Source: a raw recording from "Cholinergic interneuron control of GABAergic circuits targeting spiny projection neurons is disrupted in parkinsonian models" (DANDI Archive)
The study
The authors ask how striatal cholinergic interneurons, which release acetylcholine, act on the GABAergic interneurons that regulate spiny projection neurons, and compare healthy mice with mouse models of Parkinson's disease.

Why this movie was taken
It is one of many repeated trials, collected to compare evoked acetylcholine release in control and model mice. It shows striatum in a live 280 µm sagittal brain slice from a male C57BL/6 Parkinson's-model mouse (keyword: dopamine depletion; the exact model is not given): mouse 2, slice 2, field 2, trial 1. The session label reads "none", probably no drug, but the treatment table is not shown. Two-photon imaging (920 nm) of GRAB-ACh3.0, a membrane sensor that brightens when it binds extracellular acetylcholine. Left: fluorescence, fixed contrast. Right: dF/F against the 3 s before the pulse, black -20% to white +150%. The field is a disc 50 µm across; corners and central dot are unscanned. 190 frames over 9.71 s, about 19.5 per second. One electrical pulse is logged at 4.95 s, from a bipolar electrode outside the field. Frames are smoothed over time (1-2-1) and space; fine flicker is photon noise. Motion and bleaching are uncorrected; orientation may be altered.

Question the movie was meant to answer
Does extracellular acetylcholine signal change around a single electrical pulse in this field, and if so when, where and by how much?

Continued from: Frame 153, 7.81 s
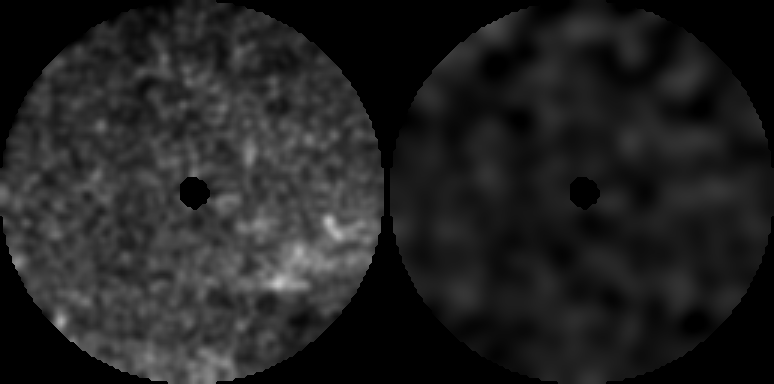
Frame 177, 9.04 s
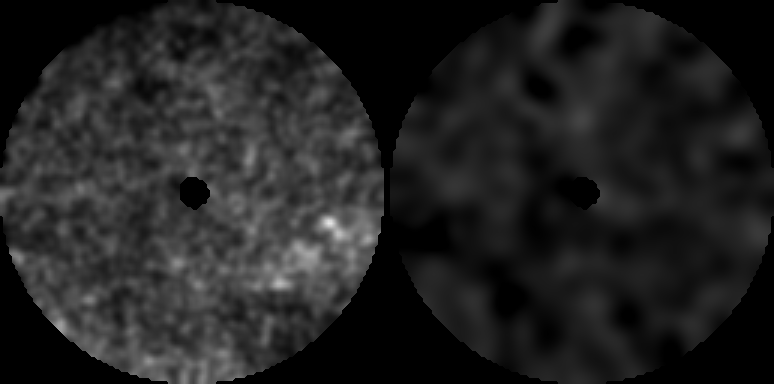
Acetylcholine stays at about its pre-pulse level from 2.9 to 4.1 s after the pulse, so the cholinergic axons show neither delayed release nor a lasting shift in output. GRAB-ACh3.0 dF/F hovers near zero or slightly below, and its dips and raised spots keep changing place. The dip beside the unscanned centre at 8.43 s is gone 0.2 s later and reappears smaller at 9.04 s, as artefacts there did before the pulse. The sensor-rich patch keeps its place and approximate brightness, so no large drift or bleaching is evident.

One pulse therefore left a single transient in this field, largely over within a second. Vesicle stores and M2/M4 autoreceptor braking could still be recovering unseen, because resting signal does not test how much the axons could release to a second pulse. Whether dopamine depletion changed the response's size or decay needs repeated trials and control slices.

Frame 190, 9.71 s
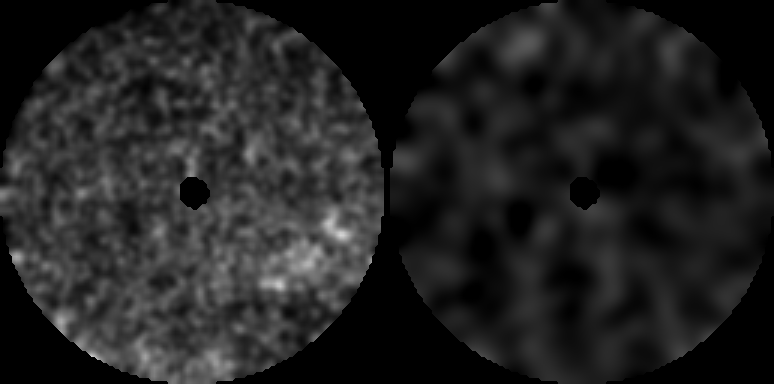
Acetylcholine stays at about its pre-pulse level to the end of the recording, 4.8 s after the pulse, with no late release or shared fall in tone. GRAB-ACh3.0 dF/F still hovers slightly below zero, at about -3% on average, as slow bleaching would leave it. A faint rise near the centre at 9.14 s soon fades, and a patch of roughly 20-30% near one edge changes shape between 9.61 and 9.71 s, in weakly fluorescent neuropil where noise is amplified. The dips beside the unscanned centre switch sides, which again fits artefact better than local clearance. The sensor-rich patch remains in place.

In this field, then, one pulse evoked a fast, field-wide acetylcholine rise that averaged about 64%, with most membranes at roughly 35-90% and the strongest side near 100-120%. It had halved by about 0.27 s after the pulse and was near rest within 0.75 s. Dopamine-depleted striatum, if this model is such, can therefore still release acetylcholine synchronously and clear it. Direct axon firing is the likeliest trigger, but without blockers, added glutamatergic drive cannot be excluded.

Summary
In striatal neuropil, cholinergic interneurons, sparse in other work but densely branched, release acetylcholine that acetylcholinesterase rapidly destroys. GRAB-ACh3.0 on nearby membranes reports what reaches it, more slowly than transmitter itself comes and goes. Until about 4.8 s most of the field showed only shifting noise and a slow sag, probably bleaching. One exception was a stretch about 15 µm across at the edge, which rose by about 20% at 2.3 s and faded within 0.3 s, probably spontaneous local release. Tonic acetylcholine is hidden in the baseline.

Around the pulse logged at 4.95 s, the signal rose across the field, from a faint rise at 4.88 s, blurred by temporal smoothing, to a field average of about 64% at 5.03 s. The axons probably fired and released together. Decline began by 5.09 s, passed half-peak near 5.22 s and approached rest by 5.70 s, as expected of one brief burst followed by hydrolysis, diffusion and sensor unbinding. To 9.71 s, I saw no second wave, and only a gradual sag to about -3%. The sensor-rich patch kept its place, so drift does not explain the transient.

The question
The movie answers clearly that the acetylcholine signal changes around the pulse, and partly where and by how much. The rise spans 4.88-5.03 s, peaks at 5.03 s and is nearly gone by 5.70 s; 5.14 s shows it already falling but still field-wide. Most neuropil reached roughly 35-90%, one side about 70-100% with patches near 120%, and a few pockets only 15-35%. These are sensor dF/F values, not concentrations. Smoothing and scan order blur exact onset; the centre leads in every field I compared, so its lead here is not evidence of spread. One unblocked trial cannot separate direct axon firing from synaptic drive, or show an effect of the Parkinson's model.

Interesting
1. Axons at one edge probably released acetylcholine on their own at 2.3 s. The brightening is well above noise, but it happened once and its source is unknown. Longer recordings before the pulse, with TTX and a muscarinic antagonist that blocks the sensor, would test whether it depends on spikes and on acetylcholine.

2. Acetylcholine reached nearly all sampled membranes, and the sensor-rich patch rose less, fractionally, than the field (about 50% against 64%). Overlapping release sites and diffusion could explain the breadth; steady background fluorescence or fewer varicosities could explain the patch. Breadth is fairly certain, mechanism is not. Weaker pulses and sparse sensor expression could reveal single sites.

3. The signal halved about 0.27 s after the pulse, so evoked transmitter did not linger long. Sensor unbinding alone probably does not set this: three other model-mouse fields halved sooner after their peaks and one control field later, and acetylcholinesterase inhibition prolonged the sensor's response in striatal slices [PMC13449880]. One field each cannot show a disease effect. Partial acetylcholinesterase inhibition, compared with the sensor's off-rate, would separate the two.

4. No undershoot beyond the slow sag followed the pulse. Cholinergic pauses depend partly on dopamine in other work, and were absent in slices from dyskinetic, L-DOPA-treated parkinsonian mice [PMC12187130], so depletion could weaken one, but low tone, residual sensor signal or noise could hide it. Confidence is low. Averaged trials with simultaneous interneuron recordings in control and model slices, with and without D2 drugs, would test it.

